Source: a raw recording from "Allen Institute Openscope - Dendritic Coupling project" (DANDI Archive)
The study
The authors image distal apical dendrites and cell bodies of layer 2/3 or layer 5 pyramidal neurons together in awake mice, to ask whether their coupling depends on how well visual input matches predictions.

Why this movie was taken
It is one of many recordings collected while habituated mice saw familiar patterns with occasional violations; this excerpt was not chosen for what it shows. Awake head-fixed female mouse 621602 (Rbp4-Cre;Camk2a-tTA;Ai93, 166 days), anteromedial visual area. GCaMP6f in layer 5 pyramidal neurons brightens as calcium rises with activity. Two planes recorded simultaneously: left, nominal 5 µm, aimed at apical dendrites; right, nominal 309 µm, aimed at cell bodies. A bright cell can ghost at the same spot in the other panel. Gabor sequences run throughout (four 0.3 s images, 0.3 s blank, every 1.5 s); pattern-violating sequences 7.9-13.6 s and 34.9-39.1 s. Running speed is listed as 0 throughout. 160 frames, 0-42.55 s; 11.2 Hz, three raw frames averaged per frame (about 0.27 s), so single Gabor images are barely resolved. Motion-corrected and denoised by the authors; fixed contrast set separately per panel. No scale; may be rotated or mirrored.

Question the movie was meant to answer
How does activity in each plane behave during regular and pattern-violating sequences, and is it related between planes?

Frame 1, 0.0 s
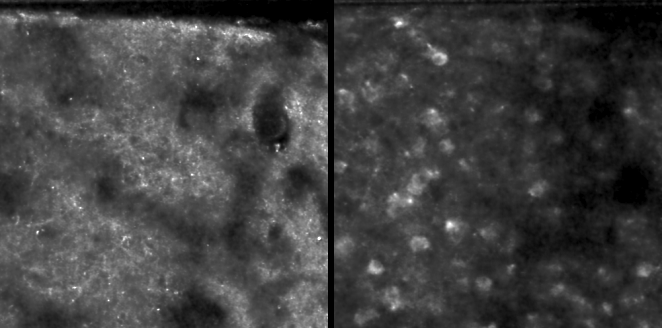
The recording samples two ends of layer 5 pyramidal neurons in an awake mouse's higher visual cortex. Their cell bodies lie deep and integrate mostly feedforward and local input, while each sends an apical dendrite up to layer 1, where its tuft meets long-range feedback. In other work, strong tuft input can trigger dendritic calcium spikes that promote bursting at the soma, and back-propagating spikes can invade the tuft. GCaMP6f reports the calcium that follows such events, lagging and outlasting the spikes. The experiment asks whether expected and pattern-violating Gabor sequences change this activity, or its coupling between compartments.

Regular sequences are running now. Near the surface, GCaMP fills a dense mesh of fine processes and bright puncta, probably tuft branches mixed with some layer 5 axons, interrupted by dark gaps that are probably blood vessels or their shadows. In the deep plane, scattered somata stand out from dim neuropil, several with darker centres, as expected when GCaMP stays out of the nucleus. One cell in the close-up has an especially bright spot at its edge. A single frame cannot separate high calcium from strong expression, so this is a baseline, and no dendrite can be traced to its soma.

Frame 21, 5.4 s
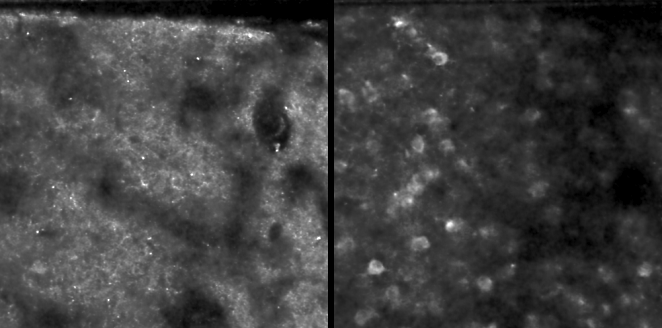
Under regular sequences, layer 5 activity is sparse but not strictly one cell at a time. Around 2.1-2.9 s a few scattered somata brighten modestly, and a bright process that appears attached to one soma flares at 2.1 and 2.9 s, several times more strongly than that soma. This could be a local dendritic event with few somatic spikes, or a process of another cell overlying it. At 4.3 s three somata then jump within one frame: a mid-field ring-shaped cell that had crept up only slightly since 2.7 s, one in the clustered group, and one farther away. The mid-field cell peaks by 4.5 s and is already lower by 5.4 s, while a neighbour barely one cell away hardly changes, so a focus shift is unlikely. Such abrupt rises fit short bursts; their coincidence may reflect shared input or chance.

Near the surface, four small sites spread across part of the field, one of them a short process, light together at 2.7-3.2 s and peak in the same frame, with no field-wide wave. They may be branches of one tuft or axon, because sibling tuft branches of a V1 layer 5 neuron usually rise together in other work (PMC6974354), or separate branches sharing input. No matching deep soma is bright, so ghosts are unlikely. Nothing here repeats with the sequences, so neither event can be tied to the Gabors.

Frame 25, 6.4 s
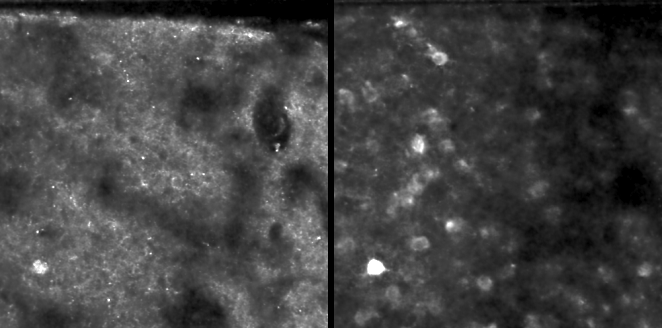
Two deep layer 5 neurons enter strong calcium transients while most neighbours stay near baseline, so firing remains sparse under regular sequences. The larger response starts in a soma that is a ring around a dark nucleus until about 5.6 s. It brightens by 5.9 s and keeps climbing to 6.4 s, when its signal clips the display and hides both the nucleus and any peak. This stepwise climb over roughly 0.8 s suggests a sustained burst or several bursts, with GCaMP6f summing the calcium. A second soma, several cell widths away, follows at 6.2-6.4 s. The overlap could reflect shared input or chance.

Near the surface, a soma-sized patch brightens at the position matching the first cell. This is most likely its ghost, not its tuft responding, so it is no evidence of coupling. The surrounding tuft mesh shows no comparable rise. Both transients begin before the violations at 7.9 s, so they mark how large spontaneous or regular-sequence events can be.

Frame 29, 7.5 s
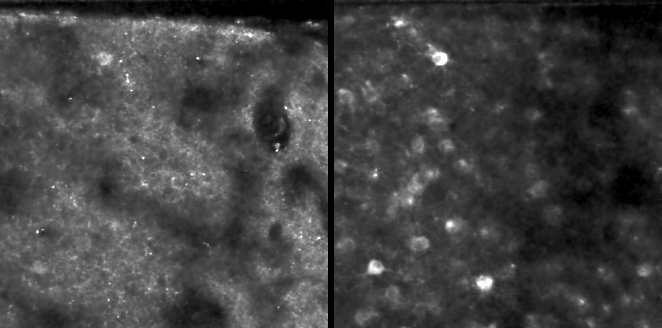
Activity passes from one small set of layer 5 neurons to another, still under regular sequences. The two somata active at 6.4 s clear their calcium at different rates. The smaller response falls most of the way to its resting ring by about 7.2 s. The larger falls steadily, its dark nucleus re-emerging from about 6.7 s, but remains raised at 7.5 s, probably because of a heavier calcium load or some continued spiking. Meanwhile a third soma, low in the field, flashes at 7.0 s and is nearly down by 7.5 s, as after a compact burst.

Between 7.2 and 7.5 s, two widely separated somata brighten within one frame: one ring-shaped cell, and the soma with the attached process. Such abrupt rises suggest bursts, unlike the earlier stepwise climb. Both precede the violations, so surprise cannot explain them; their near-coincidence may reflect shared input or chance.

Near the surface, the earlier ghost fades with its soma, and a new patch appears at the position matching the process-bearing soma, probably its ghost too. A thin process beside that patch also lights at 7.5 s. Its shape and its place outside the soma's outline make it probable real tuft or axon activity, though no field-wide wave accompanies it.

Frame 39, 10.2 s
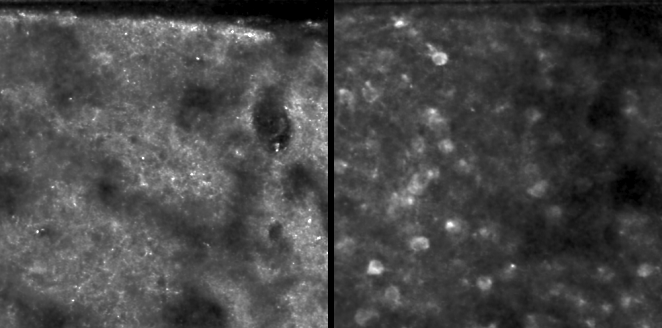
As pattern-violating sequences begin at 7.9 s, layer 5 activity stays confined to a few single cells. The process-bearing soma keeps climbing after 7.5 s. By 7.8 s its signal clips the display, hiding the nucleus, and short processes stand out around it, as expected if spikes load soma and proximal dendrites together. It probably fired for longer than one compact burst, or burst again, and because it was already at the display limit before 7.9 s the violation did not trigger it. Its calcium then clears over about two seconds, the nucleus reappearing by 8.8 s. The large responder from 6.4 s reaches a dimmer ring by about 8.0 s, then brightens again near 9.4 s and stays modestly raised, probably a few more spikes; the other ring-shaped cell from 7.5 s is nearly back to rest by 9.1 s.

Near the surface, the matching patch peaks and fades with the process-bearing soma, again fitting a ghost. The thin process beside it and a separate spot far from it also peak at 7.5-8.0 s, probably real branch or bouton activity. At 10.2 s the diffuse signal rises slightly across both planes together and one short surface process flashes. Shared neuropil activity or a small axial movement could do this; a single weak field-wide rise is poor evidence for a surprise response.

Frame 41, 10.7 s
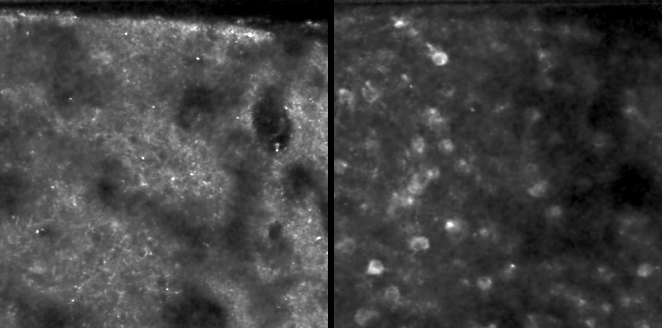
Layer 5 firing stays sparse well into the violating sequences, and the clearest new response is modest and confined to one neuron. A small mid-field soma, dim at 10.2 s, brightens slightly by 10.4 s and more clearly by 10.7 s, while the soma beside it holds steady or dims a little. That contrast favours a few spikes or a short burst in one cell over a general brightening, though a small axial shift could still contribute. Its rise falls within the violation block, but one weak response more than two seconds after onset cannot be called a surprise signal.

Meanwhile the diffuse signal between deep somata falls slightly, and the surface mesh also looks a little dimmer. Diffuse neuropil calcium may be declining in both compartments, but slight tissue movement would also affect both planes, so this is weak evidence for coupling. Near the surface, no branch or patch of tuft clearly lights up with the soma.

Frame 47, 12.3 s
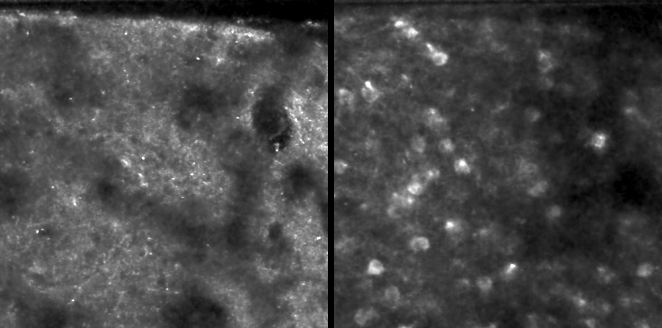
Layer 5 activity shifts from near quiet to a brief, widely shared event. From 10.7 to 11.8 s the deep cells change little. One mid-field soma then jumps at 12.0 s, and by 12.3 s about seven more join it, including one far across the field, members of the clustered group, and one brightest at a short attached process. The diffuse signal between them rises too. Many other somata stay steady, which argues against a simple focus shift. Common input or a change in arousal could recruit such a subset, although running stays at zero.

By the listed timing, the rise starts near the end of the third violating sequence. If only the fourth image is altered, as in a related Gabor design (PMC10860604), that image came on near 11.8 s, just before it. The first two sequences drew no comparable response, so surprise remains only a possibility.

Near the surface, an elongated process overlying the mid-field soma and another close by light from 12.0 s. Their shape does not match a soma outline, and the signal is strong for a ghost, so real tuft or axon activity probably contributes. Processes beside the large dark gap also brighten from 12.0 s, with no bright soma at the matching deep position. This is the best hint so far of co-activity between planes, but it does not show coupling within one neuron, and slight tissue movement could add to it.

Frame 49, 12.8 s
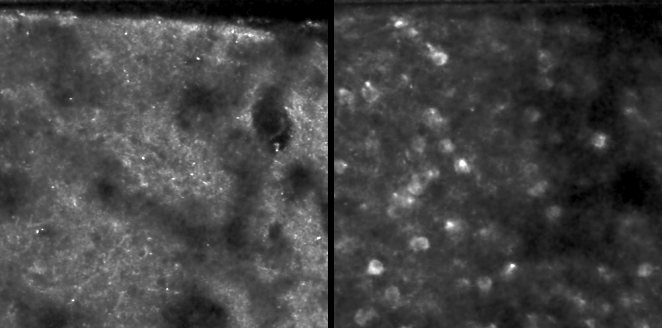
The shared layer 5 event dies away within about half a second, as expected if each recruited cell fired briefly and then cleared its calcium. The clustered somata are already dimmer at 12.6 s. The short process on its partner cell and the far soma peak at 12.6 s, then fall by 12.8 s, while the mid-field soma stays bright throughout. These staggered declines, with several neighbours nearly steady, argue against a pure focus shift and suggest different calcium loads or slightly different firing times.

By the listed timing, the fourth violating sequence starts near 12.4 s, and no new soma clearly joins. If only its fourth image is altered, as in the related design, that image has not yet appeared, so this frame cannot test whether the response repeats.

Near the surface, the processes beside the large dark gap fade over the same frames, so the possible co-activity extends to the decline, though shared arousal or slight movement could explain both. The elongated process overlying the mid-field soma peaks at 12.3 s and has lost much of its signal by 12.8 s, although that soma is then at its brightest. A ghost should have followed the soma, so this is probably mostly local tuft or axon activity.

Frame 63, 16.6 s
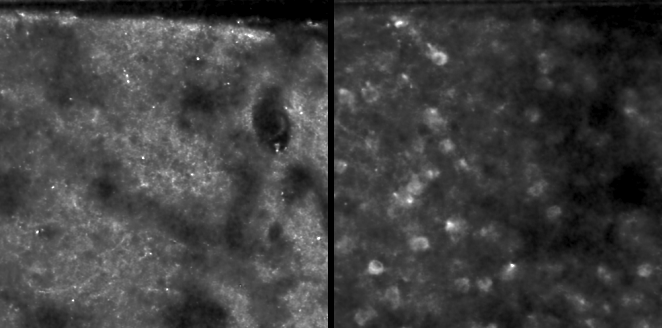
One layer 5 soma fires strongly just as the violating sequences end at 13.6 s, and surface branches flash with it. That soma, dim until 13.1 s, starts to rise at 13.4 s, peaks at 13.6 s and fades slowly to near its resting level by 16.6 s, as after a strong burst. Its rise began before regular sequences resumed, so their return did not trigger it. If only the fourth image is altered, that image came on near 13.3 s, so a surprise response is possible, but one cell on one trial cannot establish it. Meanwhile the far soma from the shared event is nearly back to baseline by 13.4 s and the mid-field soma by about 14.2 s. Other cells then fire singly: two near 14.7 s, a clustered soma at 15.3-15.5 s, and the soma with the short bright process recruited at 12.3 s, which brightens again at 16.1-16.3 s.

Near the surface, several thin processes that converge on one region light from 13.4 s, peak at 13.6 s and fade by 14.2 s. They lie a few cell widths from the soma's position, which carries its own soma-shaped patch, probably a ghost. Their shape and offset argue for real tuft or axon activity. The timing fits one neuron's dendrites and soma active together, but two cells sharing input would look the same.

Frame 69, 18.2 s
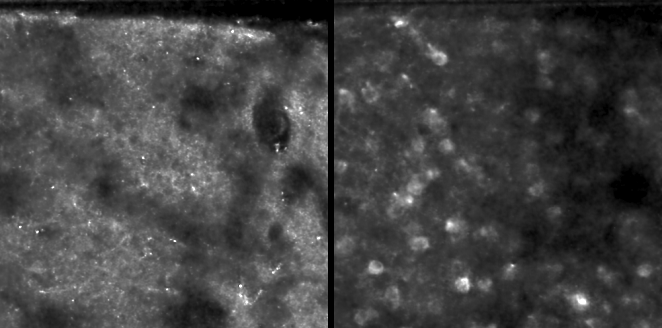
Under regular sequences, thin surface processes show several distinct calcium events, while layer 5 somata keep firing in turn. One elongated process and a spot near it flash from 17.1 s, peak at 17.4 s and fade after 17.7 s. A second, branched set lights from about 17.7 s, first in an outer segment and then in neighbouring ones by 18.2 s, and several small puncta scattered far across the field rise in the same frames. Their thin shapes rule out a simple soma ghost. Co-active scattered sites fit spread along one neuron's tuft or axon, or separate processes sharing input; tuft spikes, back-propagation and axonal firing all remain possible.

In the deep plane, one soma peaks near 17.4 s and falls by 17.7 s, as after a brief burst. Two others brighten sharply by 18.2 s, one already rising at 17.9 s. That soma matches part of the branched surface signal, so a ghost may contribute there, but the outer branch lit earlier and is probably real. Near-coincidence does not show that they belong to one neuron. The soma with the short process dims again, its renewed firing apparently over. All this occurs without violations.

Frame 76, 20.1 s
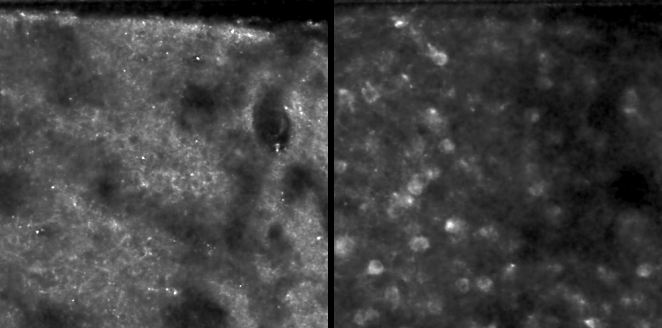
Layer 5 activity hands over from one soma to another and then quietens, still under regular sequences. The two cells bright at 18.2 s clear their calcium separately: the ring-shaped soma is nearly back to its resting ring by 18.7 s, while the other still glows and reaches baseline only by 19.3 s. As they fall, the soma with the short bright process, last active at 16.3 s, rises through 18.5 s, peaks near 18.7 s and is mostly down by 19.3 s, as after another brief burst. Its neighbours barely change. By 20.1 s two widely separated cells at the field's margins begin to brighten, perhaps by chance.

Near the surface, the branched process dims by 18.5 s and has almost vanished by 18.7 s, while the soma at the matching position is still raised. This supports real dendritic or axonal activity there, although a weak ghost could drop below visibility first. A compact spot far from either soma brightens strongly at 18.5 s and fades after 18.7 s. No soma is bright at its matching deep position, so it is probably a real branch or bouton event. It overlaps the short-process cell's firing, but nothing links the two, so coupling remains unshown.

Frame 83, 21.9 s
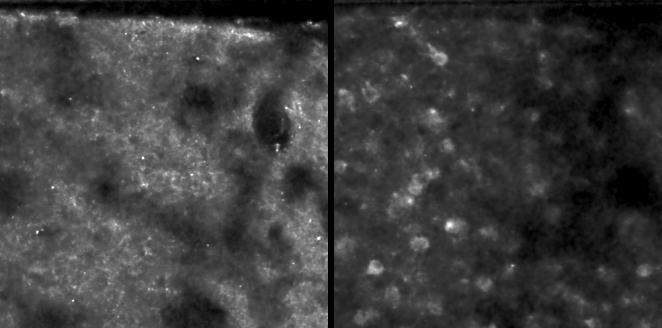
Layer 5 activity settles toward quiet under regular sequences, after the two margin cells that began to brighten at 20.1 s finish brief, separate events. The soma at one margin is already fading by 20.3 s and is faint by 20.9 s. The other, cut by the field edge, peaks near 20.3 s, then clears to near baseline by about 21.7 s. Their different peak times favour independent short bursts over one shared drive. A third, small soma at the field margin brightens briefly around 21.4 s and is dimmer again by 21.9 s, probably after only a few spikes. The clustered somata and process-bearing cell hold nearly steady, so their brightness here is mostly resting signal or expression.

Near the surface, a short row of puncta is lit at 20.1-20.3 s and has largely faded by 20.6 s. Its beaded line suggests activity in one axon or thin tuft branch, and no bright soma occupies the matching deep position, so a ghost is unlikely. It overlaps the edge soma's peak, but nothing links the two as one neuron.

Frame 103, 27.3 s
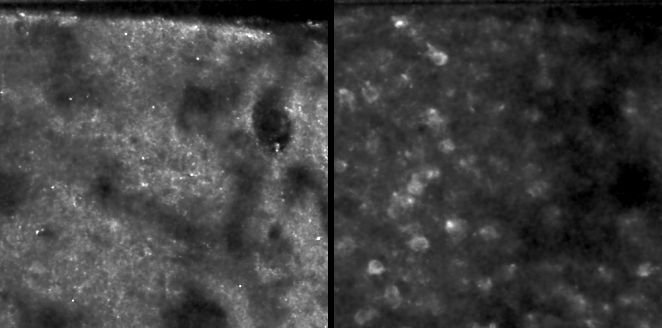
Layer 5 somata stay near quiet through several regular sequences, with most cells and the surrounding neuropil close to or slightly below their earlier GCaMP level. The regular images alone therefore do not drive a visible population response, though events lasting only a few hundred milliseconds could have been missed.

The clearest somatic change is modest. The soma with the bright spot at its edge is steady until about 24.6 s, brightens at that spot and slightly across its body by 25.4 s, and declines through 26.5 to 27.3 s. Its neighbours barely change, so a few spikes or a short burst in this one cell is likely. The spot may be the base of a dendrite, where calcium can rise quickly, or a separate overlying process.

Near the surface, several branches and puncta spread across the field light together at 26.0-26.5 s. They are largely the same sites that flashed together at 17.7-18.5 s, so this set recurs as a unit, as expected for branches of one tuft or axon (in V1, branches of one layer 5 tuft rise together; PMC6974354). The soma that brightened at the matching place at 18.2 s stays quiet this time. It is therefore less likely to be the parent, unless its tuft can fire without visible somatic calcium. Coupling remains unshown.

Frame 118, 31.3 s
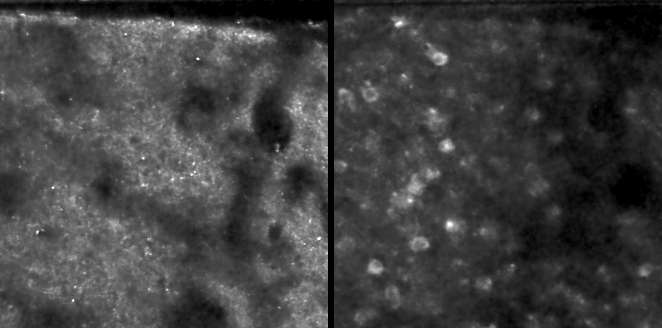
Layer 5 neurons resume firing singly or in small groups under regular sequences. The soma with the bright spot at its edge, which had been fading, jumps by 27.8 s until spot and cell body glow together, and is near its earlier level by 28.6 s. This fits a short burst loading the soma and possibly a dendrite base, though an overlying process remains possible. Members of the clustered group rise modestly at 29.7-30.0 s, a ring-shaped soma brightens around its dark nucleus at 30.0 s and is dimmer by 30.5 s, and a mid-field soma lights up at 31.3 s. Their separate timing, with neighbours nearly steady, argues against one shared drive or a simple focus shift.

Near the surface, a small group of mesh puncta brightens around 30.0-30.5 s and dims by 31.3 s, probably local axon or tuft activity, as no bright soma lies directly beneath. The puncta lie within the region of converging processes that flashed at 13.6 s, and the soma that fired with those processes also brightens faintly at 30.5 s. This second coincidence is suggestive of a shared neuron or shared input, but both signals are weak. Slow changes in the dark gaps suggest slight drift, so small mesh changes remain weak evidence.

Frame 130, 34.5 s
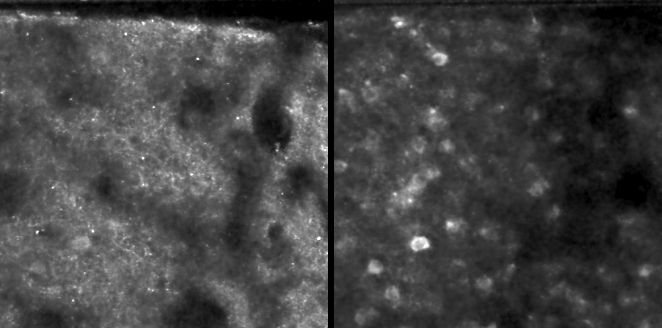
Layer 5 firing becomes prolonged in two neurons before the second violation block at 34.9 s. The process-bearing soma brightens from 31.6 s, holds a plateau to about 32.4 s and fades over the next second, while its bright process barely changes. Soma and process can thus be active separately, either because the process is poorly invaded by these spikes or because it belongs to another cell. A ring-shaped soma brightens slightly by 32.4 s, climbs to a peak near 33.5 s, dips at 34.0 s and is bright again by 34.5 s. This suggests repeated bursts, with new spikes reloading GCaMP6f before the calcium clears. Other somata fire more briefly at separate times: the mid-field cell that lit at 31.3 s peaks at 31.6 s and fades, a neighbour peaks near 32.6 s, and a cell farther away is bright at 33.2-33.5 s and down by 34.0 s. The staggering argues against one shared drive, and none of it can reflect the coming violation.

Near the surface, a soma-sized patch appears by 33.5 s at the position matching the bursting cell, probably its ghost. By 34.5 s, thin processes beside it also become visible. Their shape argues against a ghost, so they may be active tuft or axon branches, but slight axial drift could have exposed them. Coupling remains unshown.

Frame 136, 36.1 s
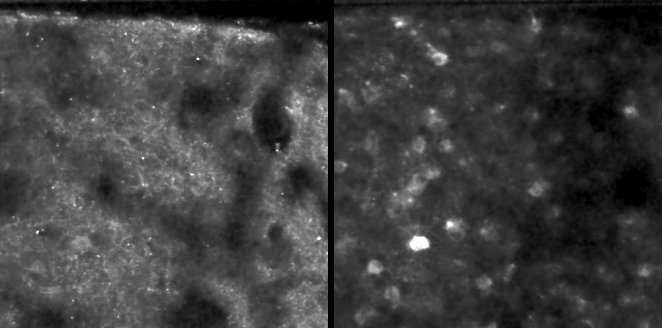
One layer 5 neuron stays strongly active across the start of the second violation block, while others fire briefly around it. By 34.8 s its signal fills in over the nucleus, and it stays near or above the display limit through 36.1 s. Continued bursting probably reloads its calcium, but it began before the block.

Two somata several cell widths apart rise in the same frame at 34.8 s: a mid-field cell that clears most of its calcium by about 35.6 s, and another that peaks at 35.1 s. A lower soma, creeping up since before the block, peaks at 35.3 s, and two others brighten slightly near then. Shared drive or a sequence-onset response is possible. However, the shared rise is too close to 34.9 s to order securely, and if only the fourth image is altered, as in a related Gabor design (PMC10860604), these responses precede it. No soma clearly joins at 35.6-36.1 s, around the expected time of that image.

Near the surface, the matching patch is brightest at 35.3-35.6 s and dims by 36.1 s while the bursting soma stays near the display limit, weakening my ghost reading, although clipping hides how the soma's true signal changed. The fine processes beside it also fade, without clear tuft activity that tracks the soma.

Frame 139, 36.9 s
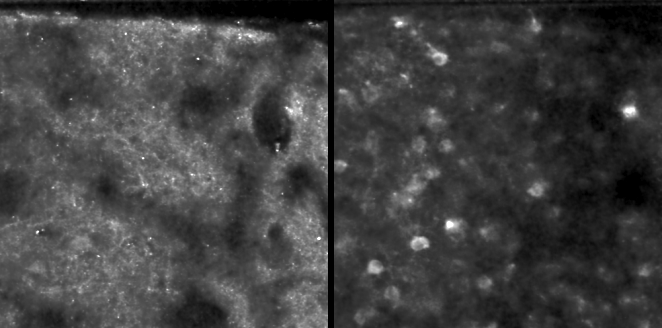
The sustained bursting seems to be ending in one layer 5 neuron while others fire in turn. The long-active soma drops from display saturation at 36.1 s to a visible cytoplasmic ring by 36.4 s and dims further by 36.9 s, as expected when spiking slows and GCaMP6f clears. The nearby soma with the bright spot at its edge brightens at 36.4-36.7 s, then eases, and a cell at the field margin peaks at 36.4 s. A distant soma rises at 36.7 s and sharply by 36.9 s, probably a compact burst. Most other somata hold steady, so a focus shift is unlikely.

By the listed timing, the second violating sequence begins near 36.4 s, but these staggered responses cannot be separated from spontaneous firing.

Near the surface, the mesh beside the large dark gap brightens slightly at the position matching the distant soma, so a ghost is likely. This is not the far responder of 12.3 s, which lies several cell widths away. The soma now bright was quiet at 12.3 s, so the surface activity seen beside the gap then cannot have been its ghost, and the earlier hint of co-activity stands. No distinct tuft branch lights up now.

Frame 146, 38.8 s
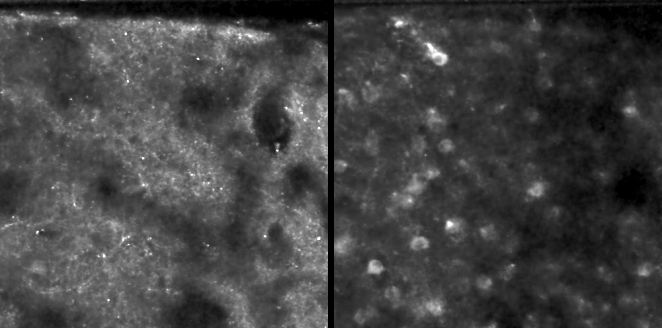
Layer 5 firing passes to the process-bearing soma, and its soma and process behave differently, while thin processes near the surface have their own calcium events. The distant soma clears by about 37.5-38.0 s, fitting a compact burst, and a mid-field soma peaks near 37.2 s and then eases. The process-bearing soma jumps at 37.7-38.0 s and falls by 38.3-38.5 s. Its bright process lags: it rises only partly at 38.0 s and then climbs to a peak at 38.8 s, when the soma regains only part of its brightness. Two somatic bursts, the second with more dendritic calcium, could explain this. However, the process also flared with little somatic signal near 2 s, and stayed dim when the soma fired near 32 s, so it may instead belong to another cell. A soma lower in the field also brightens at 38.8 s. The third violating sequence begins near 37.9 s, but these timings do not establish a surprise response.

Near the surface, a thin process at the margin lights at 37.5 s and weakens by 38.3 s. At 38.8 s it glows again, along with a separate branched set. No newly bright soma clearly accounts for them, so active tuft or axon branches are probable, but their parent cells remain unknown.

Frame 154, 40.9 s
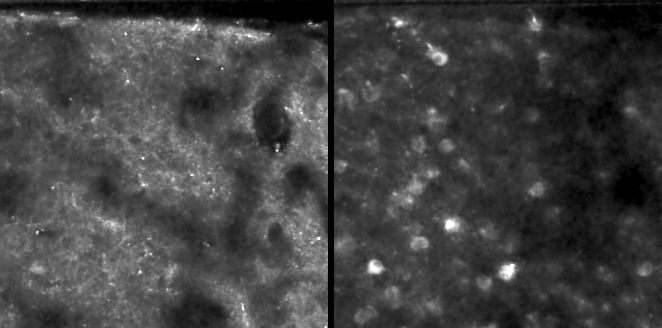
A broad surface event and a few somatic bursts accompany the end of the second violation block at 39.1 s. The lower soma already rising at 38.8 s peaks at 39.1 s and is mostly clear by 39.6 s, fitting a compact burst; a dim soma far across the field peaks at 39.3 s. A ring-shaped soma then peaks at 39.6-39.9 s and partly recovers. The bright process on the process-bearing cell dims, but flares again at 40.1-40.4 s as strongly as at 38.8 s, with much less change in the soma. At 40.7 s a previously dim soma brightens, and by 40.9 s it nears the display limit while the soma with the bright spot and a distant margin cell join it. Shared input or arousal is possible, and no violation is running by then.

Near the surface, about a dozen thin processes and puncta spread across the field, including oblique ones beside the dark gaps, light at 39.1-39.3 s and mostly fade by 39.6 s. This is the widest surface event so far. It follows the likely altered image (near 38.8 s, if the fourth) by about 0.3 s, but earlier sequences in this block drew nothing similar. At 40.9 s, patches matching the bright somata are probably at least partly ghosts. A thin process at the lower margin has no bright matching soma, so it is better evidence of real surface activity, but not of coupling.

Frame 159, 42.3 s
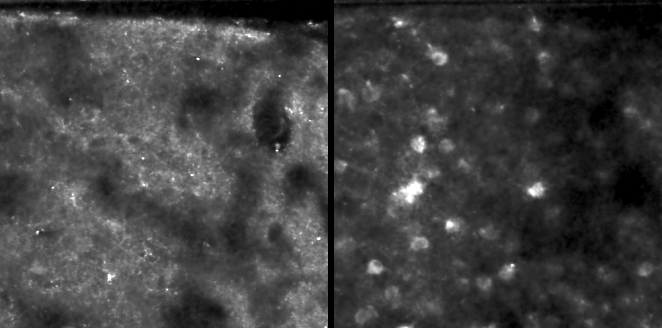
Layer 5 firing hands over from one set of cells to another under regular sequences, ending in a near-synchronous event. The shared group from 40.9 s clears at different rates. The distant margin cell peaks at 41.2 s and fades more slowly, while the soma with the bright spot returns to its resting pattern by 42.3 s; its edge spot still stands out, but it is about as bright as before the event, so this is baseline rather than slow clearance. A mid-field soma climbs from 41.5 s and peaks around 41.7-42.0 s. By 42.3 s, clustered somata and a soma several cell widths away jump within one frame while several neighbours hold steady. This suggests compact bursts, perhaps from shared input, but no violation is needed.

Near the surface, the margin cell's patch rises and falls with it, fitting a ghost; patches matching the mid-field soma at 41.7-42.0 s and the cluster at 42.3 s are probably others. Of the surface signals at 41.2-41.5 s, one overlies the soma that brightened at 40.7-40.9 s and may be its ghost. A branched cluster of puncta nearby, and a short process lit at 42.3 s, have no bright matching soma, so they are probably real axonal or tuft events. No surface process can yet be traced to a soma, so coupling remains unresolved.

